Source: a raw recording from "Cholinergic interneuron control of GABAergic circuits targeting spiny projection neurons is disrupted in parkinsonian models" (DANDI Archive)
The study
The authors ask how striatal cholinergic interneurons, which release acetylcholine, act on GABAergic interneurons that regulate spiny projection neurons, in healthy mice and Parkinson's disease models.

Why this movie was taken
It is one of many repeated trials measuring electrically evoked acetylcholine release in control and model mice; it was not chosen for what it shows. It comes from a male C57BL/6 Parkinson's-model mouse (keyword: dopamine depletion; mouse 2, slice 3, field 3, trial 2). A live 280 µm sagittal brain slice is imaged by two-photon microscopy (920 nm). GRAB-ACh3.0 is a membrane sensor that brightens on binding extracellular acetylcholine. Any drug present in this trial is not stated. Left: fluorescence, fixed contrast. Right: dF/F against the 3 s before the pulse, black -20%, white +150%, so no change is dark grey. The field is a disc 50 µm across; black corners and central dot are unscanned. 189 frames, about 51 ms apart, 0 to 9.658 s. One electrical pulse is logged at 4.95 s, from a bipolar electrode outside the field. Frames are smoothed over three frames and in space (more on the right), which blurs onsets and fine detail; flicker is photon noise. Motion and bleaching are uncorrected. No cells are labelled.

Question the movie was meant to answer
Does sensor fluorescence change around the electrical pulse in this field, and if so when, where and for how long?

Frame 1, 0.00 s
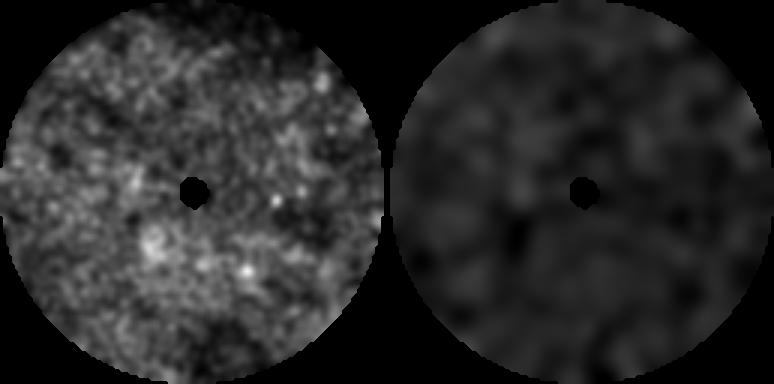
The striatal neuropil is at rest here, about five seconds before the pulse, with no sign of a coordinated acetylcholine release event. The ratio map stays near the no-change level, and its faint light and dark patches are what photon noise would give, so they cannot be read as local release.

GRAB-ACh3.0 sits in the membranes of cells expressing it, giving a dense, grainy signal that probably comes from intermingled dendrites and axons. The dim pockets may be unlabelled somata or vessels, and the few bright spots may be sensor-rich processes or trapped protein; none can be identified as a cholinergic terminal.

In other work, cholinergic interneurons are a small percentage of striatal neurons, yet they fire spontaneously and send out very dense axons. Acetylcholinesterase clears their transmitter quickly, and muscarinic autoreceptors and dopamine D2 receptors restrain release. Dopamine loss should remove the D2 brake, though how that changes release in this model is what such trials measure. Resting fluorescence may include some tonic acetylcholine, but a relative measure cannot show how much.

The pulse should excite cholinergic axons directly, and perhaps inputs that drive them. The sensor will then report the balance of release, spread and breakdown, slowed by its own kinetics.

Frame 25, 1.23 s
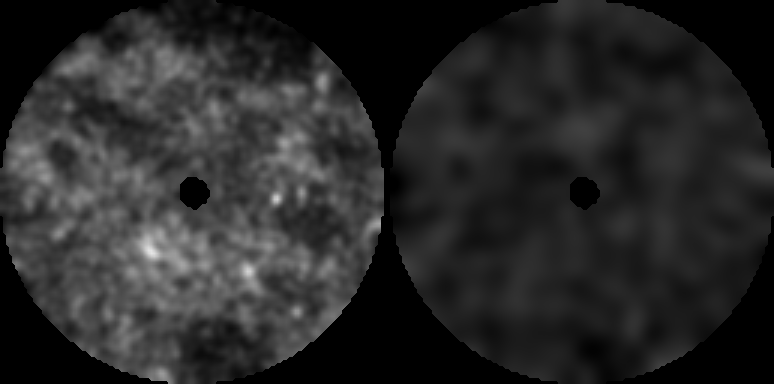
The striatal neuropil stays at rest, with no release event that the sensor can resolve over these 1.2 s. Light and dark patches in the ratio map change place from one sampled frame to the next, and none persists or spreads, so they still fit photon noise. The field as a whole starts about 3 to 4% above its later pre-pulse level and has slipped to about 2 to 3% by now. The same early slip of a few percent appears in four other trials, including two from control mice, so bleaching or settling of the optics explains it better than a falling acetylcholine level.

This quiet does not show that the cholinergic interneurons are silent. In other slices they keep firing on their own, about once every half second (PMC12187130), but unsynchronised spikes could each release too little acetylcholine, cleared too fast by acetylcholinesterase, to rise above the noise, while a steady tone would be hidden in the reference level.

The larger dim pockets and several bright spots hold their places, so they are real, stable structures in the tissue, and the slice has moved little.

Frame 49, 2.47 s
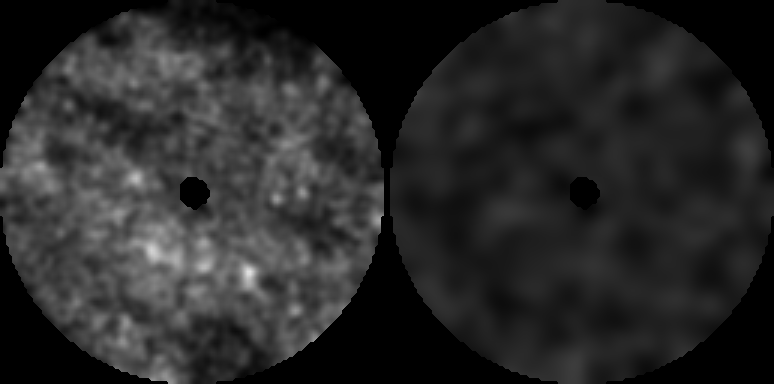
The striatal neuropil is still at rest, about 2.5 s before the pulse, and the sensor shows no release event. Patches in the ratio map come and go between sampled frames without spreading or recurring in one place, including in the area that varied most, while the dim pockets and main bright spots keep their positions.

The cholinergic axons therefore show no resolvable spontaneous, synchronised release here. That would fit a slice in which most cortical and thalamic drive has probably been cut, leaving any interneuron firing uncoordinated, but the sensor does not report spikes, so silent cells would look the same.

From about 1.95 s the tissue is inside its own reference window, so an average near zero is now partly built in. It is the flatness over time that supports a steady acetylcholine level.

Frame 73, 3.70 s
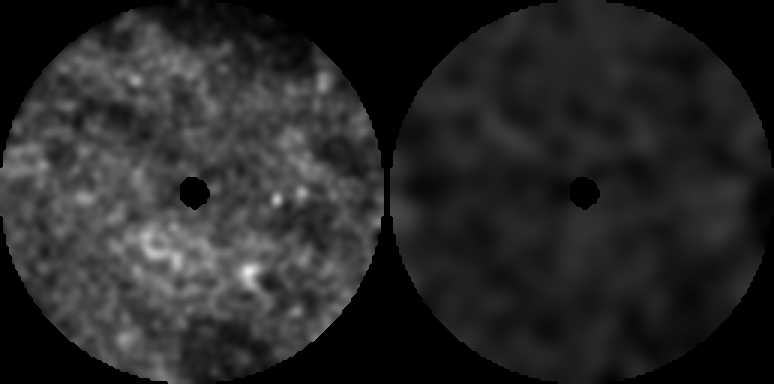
The neuropil stays at rest, now about 1.25 s before the pulse, and the sensor still resolves no acetylcholine release. Slightly lighter and darker patches in the ratio map, including the pair near the edge of the field at 3.70 s, are absent or elsewhere about 0.2 s earlier, so they match photon noise better than release from a fixed group of axons. The dim pockets and the main bright spots keep their places.

In other work, cholinergic interneurons can fire together when shared inputs drive them, and dopamine loss has been reported to alter their firing. This field shows no such synchrony before stimulation, although weak or scattered release would escape detection. Release and breakdown are probably near balance, leaving any ambient acetylcholine roughly constant. That steadiness means that a large, abrupt rise at the pulse would be hard to attribute to spontaneous drift.

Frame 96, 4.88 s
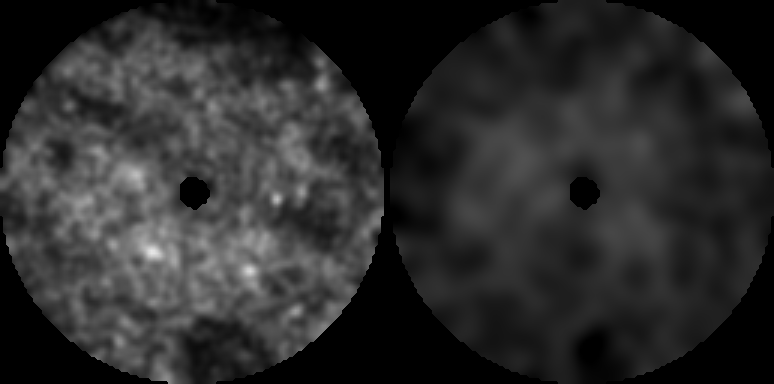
The neuropil is probably still at rest at this label, and the faint brightening is the first trace of acetylcholine release that follows the pulse. The sensor stays flat through 4.83 s, then at 4.88 s reads about +12 to 18% in the inner half of the field and about zero toward the rim, while the dim pockets hold their places.

The label precedes the pulse logged at 4.95 s, but three-frame averaging mixes in a quarter of the next frame, whose scan spans the pulse. Four other trials with the same pulse time, two from control mice, brighten in this same frame and the same central zone. This is therefore borrowed signal, not spontaneous release before the pulse.

The central zone is just as much a matter of timing. A scan that ends near the centre would sample the centre after the pulse and the rim before it, so the dark rim need not mean less release there. Within the zone the rise is diffuse, as expected if many terminals release together and transmitter spreads between them, though spatial smoothing would also merge separate sites. A brief electrical artefact remains possible; persistence and decay in later frames should separate it from acetylcholine binding.

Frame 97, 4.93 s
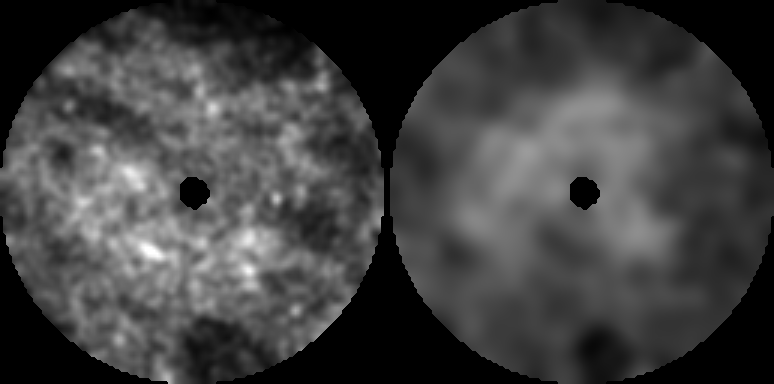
Cholinergic axons have now released enough acetylcholine to drive the sensor well above rest wherever the scan has passed since the pulse. Within one frame, the ratio rises from a faint increase to about +55% in the central neuropil, and the raw fluorescence brightens too. Areas that had begun to lighten at 4.88 s strengthen together, with no wave crossing the field. This fits many terminals being excited almost simultaneously, with sensor binding still outpacing acetylcholine loss.

The rim reads only about +15 to 20%, but four other trials, in other fields, slices and mostly other mice, show the same bright centre and late rim in this frame. A shared geometry of that kind belongs to the scan order, because release sites would not sit in the same place each time. The rim was mostly sampled just before the pulse and borrows its rise from the next frame.

The dim pocket near the lower edge has not risen. It lies in that early-scanned rim and its few sensor photons make it noisy, so its quiet says little yet about acetylcholine there or about an electrical artefact. Averaging across the pulse also makes the rise look slower and earlier than it was.

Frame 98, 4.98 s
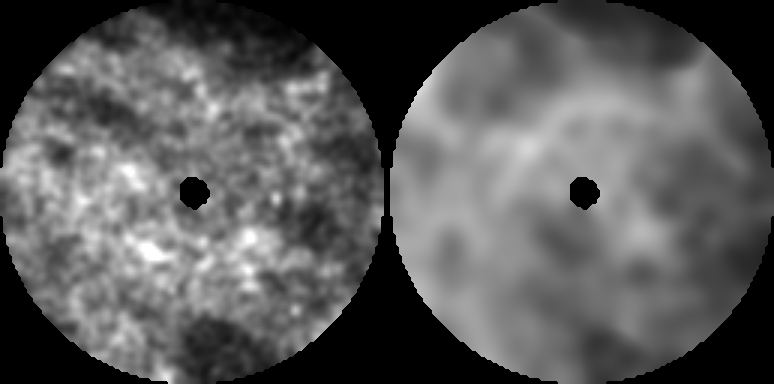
Acetylcholine is now raising the sensor signal across nearly the whole field, as the side that lagged at 4.93 s catches up. The neuropil at that edge goes from about +20 to 30% to roughly +80 to 90% within one frame, matching or exceeding much of the centre, which climbs more slowly and may be nearing its peak.

The earlier centre-first pattern was therefore probably mostly scan order and frame averaging. Outward diffusion fits less well, because acetylcholine would have to cross many micrometres in about 50 ms while acetylcholinesterase breaks it down. Local terminals across the field more likely released almost together.

The response is still uneven: the opposite edge rises less, and a small weak patch on the strongly responding side stays in place across both frames. These may reflect less sensor membrane or fewer active terminals, but averaging makes neighbouring frames share data. The pocket near the lower edge has lightened slightly, perhaps from blurred neighbouring signal, and still lags. No decline is visible yet, so clearance has not overtaken sensor binding.

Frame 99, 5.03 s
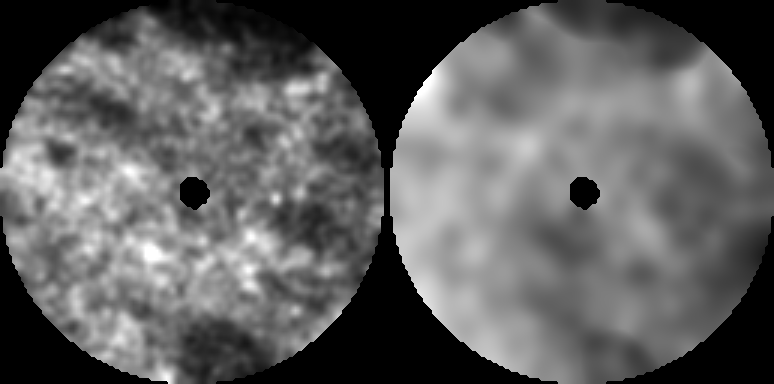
Acetylcholine binding to the sensor is at or just past its peak, and the centre has already begun to fall, from about +76% to +68%. One side still climbs, from about +80% to +95%, and the opposite edge rises too, to about +45%. The averaging has now left the pre-pulse frames behind in the centre, but the rim still carries a share of a scan made before the pulse, so its later peak is expected from sampling and does not show later release. The true peak probably came within about 0.1 s of the pulse everywhere, and release itself may already have ended, because the sensor's own kinetics outlast a brief burst.

The strong side also brightens in raw fluorescence, so more sensor is active there. Its roughly twofold lead over the opposite edge, at the same distance from the centre, cannot come from scan radius alone, which leaves stronger local release, slower clearance or a more responsive sensor population. The near-saturated patch at the extreme rim is weaker evidence, since edge smoothing or a low baseline can inflate a ratio.

The small weak patch I described as fixed on this side has largely filled in, so it was probably noise or delayed signal rather than a lasting gap in release. A larger weak zone beside the centre persists.

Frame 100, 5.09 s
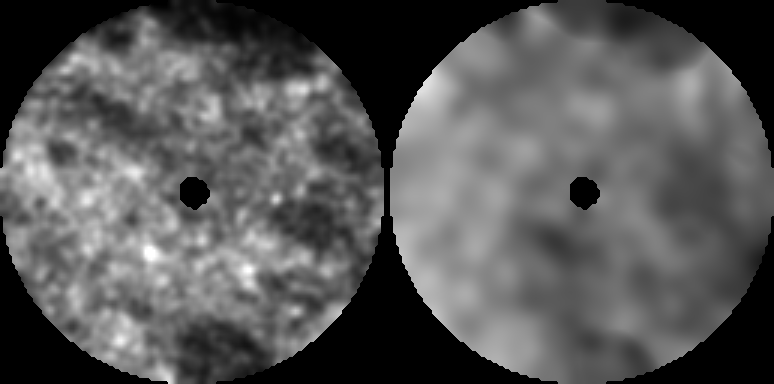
Loss of acetylcholine from the sensor now outpaces binding across the whole field, about 0.14 s after the pulse. The strongly responding side falls from about +95% to +82% and its raw fluorescence dims, the opposite edge from about +45% to +39%, and the centre, which had begun falling a frame earlier, from about +68% to +54%. The fall is broad and does not move across the field as a front, as local breakdown by acetylcholinesterase, diffusion and sensor unbinding would predict.

Strong and weak areas keep their ranking. The weak zone beside the centre drops to about +20 to 25%, although it holds some of the brightest resting fluorescence nearby, so missing sensor is a poor explanation. A high baseline of unresponsive fluorescence would lower its ratio, but its absolute brightening is also smaller than that of its surroundings, so fewer active terminals or a less responsive membrane may contribute.

The signal now outlasts any averaging across the pulse, making a brief electrical artefact unlikely.

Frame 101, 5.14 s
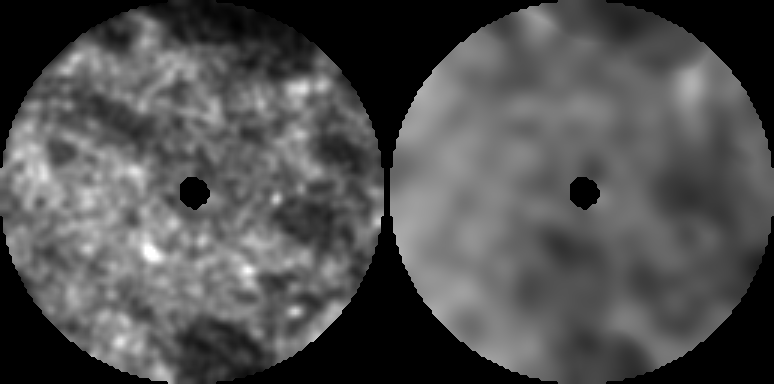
Sensor decay is now established, because sensor-bound acetylcholine keeps falling across most of the field. The strongly responding side slips from about +82% to +71%, and the centre from about +54% to +46%. The field loses about 14% of its remaining signal per frame, which is slower than the rise. Two processes can set this slope, the sensor letting go of acetylcholine and the removal of free transmitter. Sensor unbinding alone is unlikely to set it, because the same sensor loses 20 to 25% per frame in three of four other trials, and in other striatal slices an acetylcholinesterase inhibitor lengthens the GRAB-ACh3.0 response to a single pulse (PMC13449880). Clearance in this slice may therefore be slower, though temperature and any drug are unstated. No second rise suggests renewed release, although a small late component could hide within the decay.

The near-saturated rim patch falls back toward its neighbours, supporting caution about it as a release site. The weak zone beside the centre stays in place at about +18%. One patch near the opposite edge holds its brightness, but in one small area noise could explain that as well as slower clearance.

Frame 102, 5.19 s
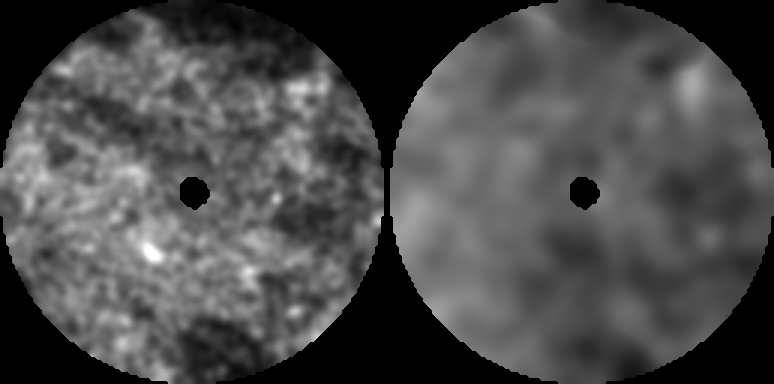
Acetylcholine continues to leave the sensor about 0.24 s after the pulse. The strongly responding side drops from about +71% to +61%, and the centre from about +46% to +41%. The gap between them narrows in percentage points, but the strong side stays about one and a half times the centre, as expected if each area loses a similar fraction of its signal per unit time, so slower clearance is a poor explanation for the larger peak on that side. The pace suggests a time constant of roughly a third of a second, too slow here to be read as sensor unbinding alone.

The patch near the opposite edge still holds at about +85 to 90%, making single-frame noise less likely, although averaging shares data between frames. It overlies a bright structure that also stays bright in raw fluorescence, while the tissue as a whole has not shifted sideways by even a tenth of a micrometre. A sensor-rich process keeping acetylcholine longer, or a local or axial movement of that process, could explain it. The weak zone beside the centre remains low, at about +18%.

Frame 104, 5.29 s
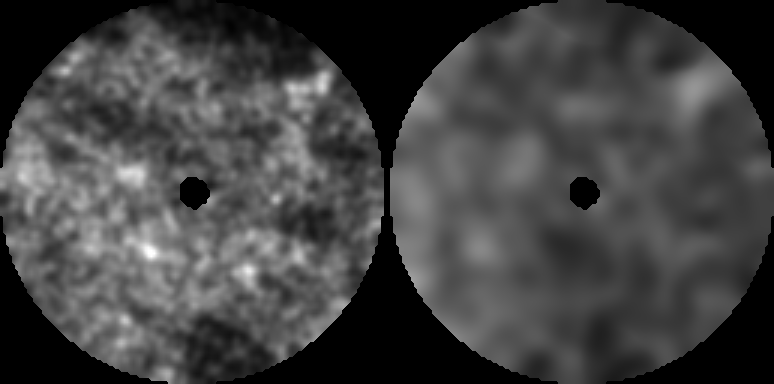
Acetylcholine keeps leaving the sensor about 0.34 s after the pulse, and the neuropil is now about half as far above rest as at its peak. The centre falls from about +41% to +31%, the strongly responding side to about +47% and the opposite edge to about +25%, with raw fluorescence dimming too. The strong side still leads by about one and a half times, so the large areas keep their ranking, as a shared fractional decay predicts.

As the sensor signal fades, its patchiness stands out more. A small patch on the strong side brightens slightly while its surroundings fall, but averaging links these frames and noise could produce it, so it is not good evidence of renewed release.

The patch near the opposite edge stays well above its neighbours, at about +75%, beside a dark patch near rest. The dark patch overlies dim tissue with little sensor, so the pair need not mean that a structure has shifted, and the field as a whole has not moved sideways. Slow local clearance and movement in depth both remain possible.

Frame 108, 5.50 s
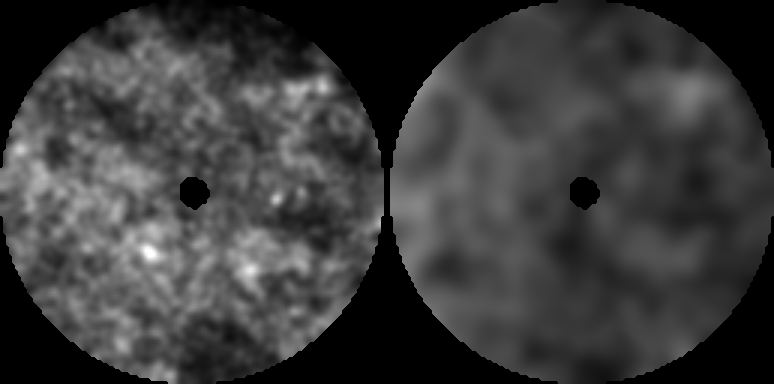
The decay of sensor-bound acetylcholine becomes uneven about 0.55 s after the pulse, because the strong side nearly stops falling while the rest continues. Between about 5.3 and 5.5 s the strong side slips only from about +47% to +39%, while the centre falls from about +31% to +20% and the opposite edge from +25% to +15%. An emptying sensor should lose a constant fraction per frame, so this shoulder is not just the usual slowing of a decay. A little further release from axons on that side or slower local clearance would hold the signal up, and so could a slight movement in depth. Four other trials show no such shoulder this high on the decay, and sideways movement is excluded.

The small patch that brightened on the strong side fades by 5.39 s, supporting noise for that spot. Two dark patches also develop on that side, where raw fluorescence changes too, so noise or slight focal change could explain them as well as faster local clearance.

The patch near the opposite edge holds above +70% until 5.45 s and is now falling, near +60%. The weak zone beside the centre is almost at rest, having lost signal proportionally faster than its surroundings, so not every area shares one decay.

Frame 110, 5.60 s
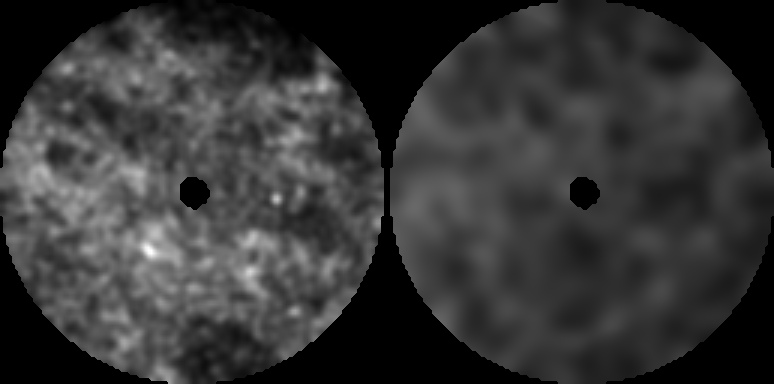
Acetylcholine leaves the sensor quickly again about 0.65 s after the pulse, which ends the strong side's shoulder without a second rise. In 0.1 s the strong side drops from about +39% to +30%, while the centre slips only from about +20% to +17% and the opposite edge from +15% to +11%. The strong side is therefore still well above the rest, but its lead is shrinking. Brief extra support, such as a little late release that has now stopped, would give this sequence, though a small movement in depth that reverses would look similar.

The patch near the opposite edge, which had outlasted its neighbours, drops from about +60% to +30% in the same 0.1 s, and the bright structure beneath it dims in raw fluorescence. Such a sudden loss after a long hold fits poorly with slow local clearance alone. Its coincidence with the end of the shoulder on the far side points to a cause shared across the field, perhaps a slight change of depth, although the centre hardly took part.

On the strong side, most dark patches change shape or place between frames, so they do not mark sites of faster breakdown. The weak zone beside the centre stays near rest.

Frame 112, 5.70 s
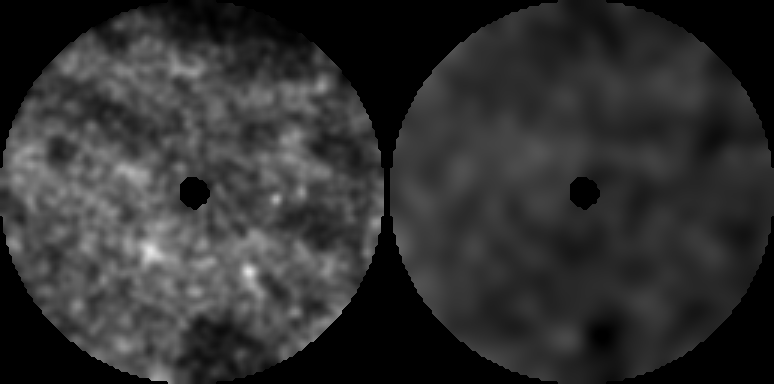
Acetylcholine has now largely left the sensor about 0.75 s after the pulse. The strong side falls from about +30% to +19%, the centre from +17% to +12% and the opposite edge from +11% to +6%. The strong side loses over a third of its remaining signal in 0.1 s, faster than it fell just after the peak, so whatever held it up during the shoulder has gone. The neuropil still keeps its order of strong side, centre and opposite edge, now within a narrow range above rest, with no second rise. A residue this small could be slow sensor unbinding, but weak ongoing release or baseline drift would look the same, so full recovery needs later frames.

A small spot near the lower edge darkens over two frames to below rest. It lies within the dim pocket, where few sensor photons make the ratio noisy and a slight shift of the pocket would matter, so it is not good evidence that acetylcholine fell below its resting level. The patch near the opposite edge no longer stands out strongly, which weakens the case for lasting slow clearance there.

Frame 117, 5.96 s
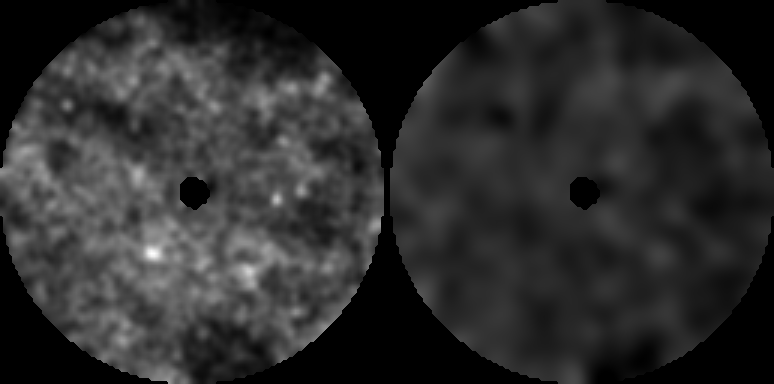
The neuropil is back close to rest about 1 s after the pulse, as the last sensor molecules probably release their acetylcholine. Most of the field slips from about +10 to 20% to very roughly +5 to 10% over 0.26 s. That small, gradual loss is visible mainly as a broad darkening on one side of the centre, and flicker between frames is now about as large as the remaining signal. No second coordinated rise interrupts it, so nothing here suggests delayed or repeated release by the cholinergic axons, though weak asynchronous release would be hidden.

The below-rest spot in the dim pocket fades, and another appears nearer the rim, supporting noise or slight movement over a real local fall in acetylcholine. A dark spot that comes and goes over another dim band reads the same way. One bright structure fades as another sharpens, without matching ratio changes, so photon noise or slight focal drift is likelier than local release.

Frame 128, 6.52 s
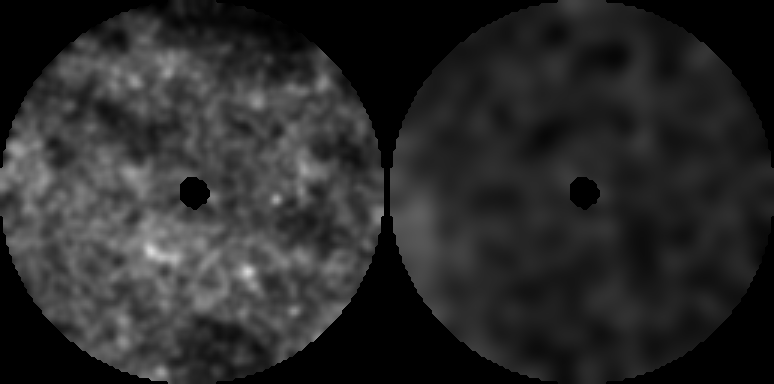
Most of the neuropil has returned essentially to rest about 1.6 s after the pulse, but acetylcholine may be rising again on part of the strongly responding side. The centre slips from about +9% to +4% and the opposite edge stays near zero, with no second field-wide rise. The last part of this tail could reflect sensor unbinding, slow clearance or slight bleaching.

At the edge of the strong side, an area about 12 µm along the rim brightens from about 6.25 s. It averages near +30% at 6.32 s, with its brightest point near +60%, dips to about +22% and climbs to about +32% at 6.52 s. Raw fluorescence rises by the same fraction, and tissue several micrometres further in rises by about 15%, so this is neither a single noisy frame nor edge smoothing alone. Nothing comparable occurred at this edge before the pulse. A small local release by cholinergic axons, strongest just outside the field, is a reasonable explanation. The tissue has not moved sideways, but a local movement in depth would look similar. Below-rest spots elsewhere come and go, as noise would.

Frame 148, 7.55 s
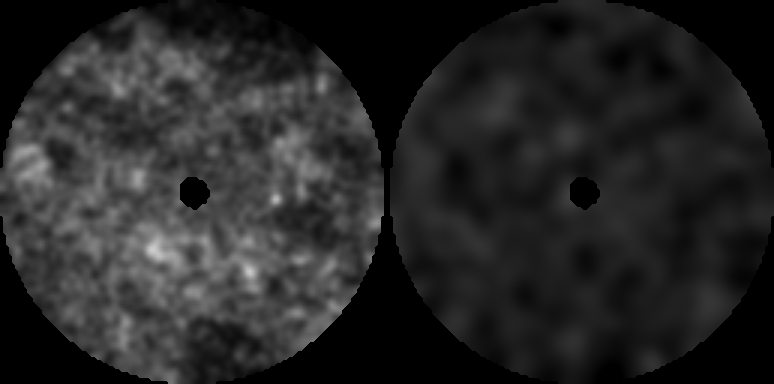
The neuropil returns to rest by about 7.4 s, after one more local rise on the strongly responding side and no second field-wide acetylcholine release. The rim area there falls from about +32% to +10% by 6.68 s, climbs again to about +26% near 6.93 s and is back near zero by 7.35 s. Raw fluorescence follows it both times, tissue further in rises by about 10% the second time, and the centre stays within 3% of rest. Each fall takes about 0.2 to 0.3 s, much like the evoked decay, so sensor binding remains a fair explanation. In other slices cholinergic interneurons fire on their own about twice a second (PMC12187130), so scattered spikes in nearby axons could give such rises. The sensor does not report spikes, the area is cut by the field edge, and movement in depth is not excluded.

In other work, cholinergic interneurons can pause after a synchronous burst. The field shows no sustained dip below rest, but if tonic acetylcholine contributes little to this signal, a pause would be invisible. The return to the pre-pulse level also suggests little net bleaching or lasting change in ambient acetylcholine.

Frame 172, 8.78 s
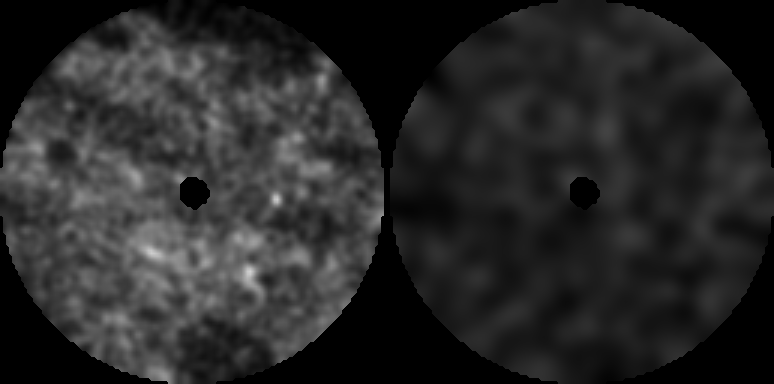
The neuropil stays at rest from about 2.6 to 3.8 s after the pulse, and the sensor shows neither a second field-wide acetylcholine release nor a sustained drop. Ratio patches remain near zero and mostly change place between sampled frames, while the main dim pockets persist. The single pulse therefore evoked one field-wide response, and the side that brightened again at its edge after 6 s is now quiet. Sparse or unsynchronised release would still be hidden.

One small area at the rim falls below rest at 8.17 s, returns near rest at 8.37 s, then darkens again at 8.58 and 8.78 s, spreading inward as it weakens. A local fall in tonic acetylcholine is possible, but recovery between dips and the lack of a matching change elsewhere make edge noise or slight movement likelier. A sensor-bright structure nearby also loses contrast in raw fluorescence while the adjoining dim pocket stays, which would fit a small focal shift.

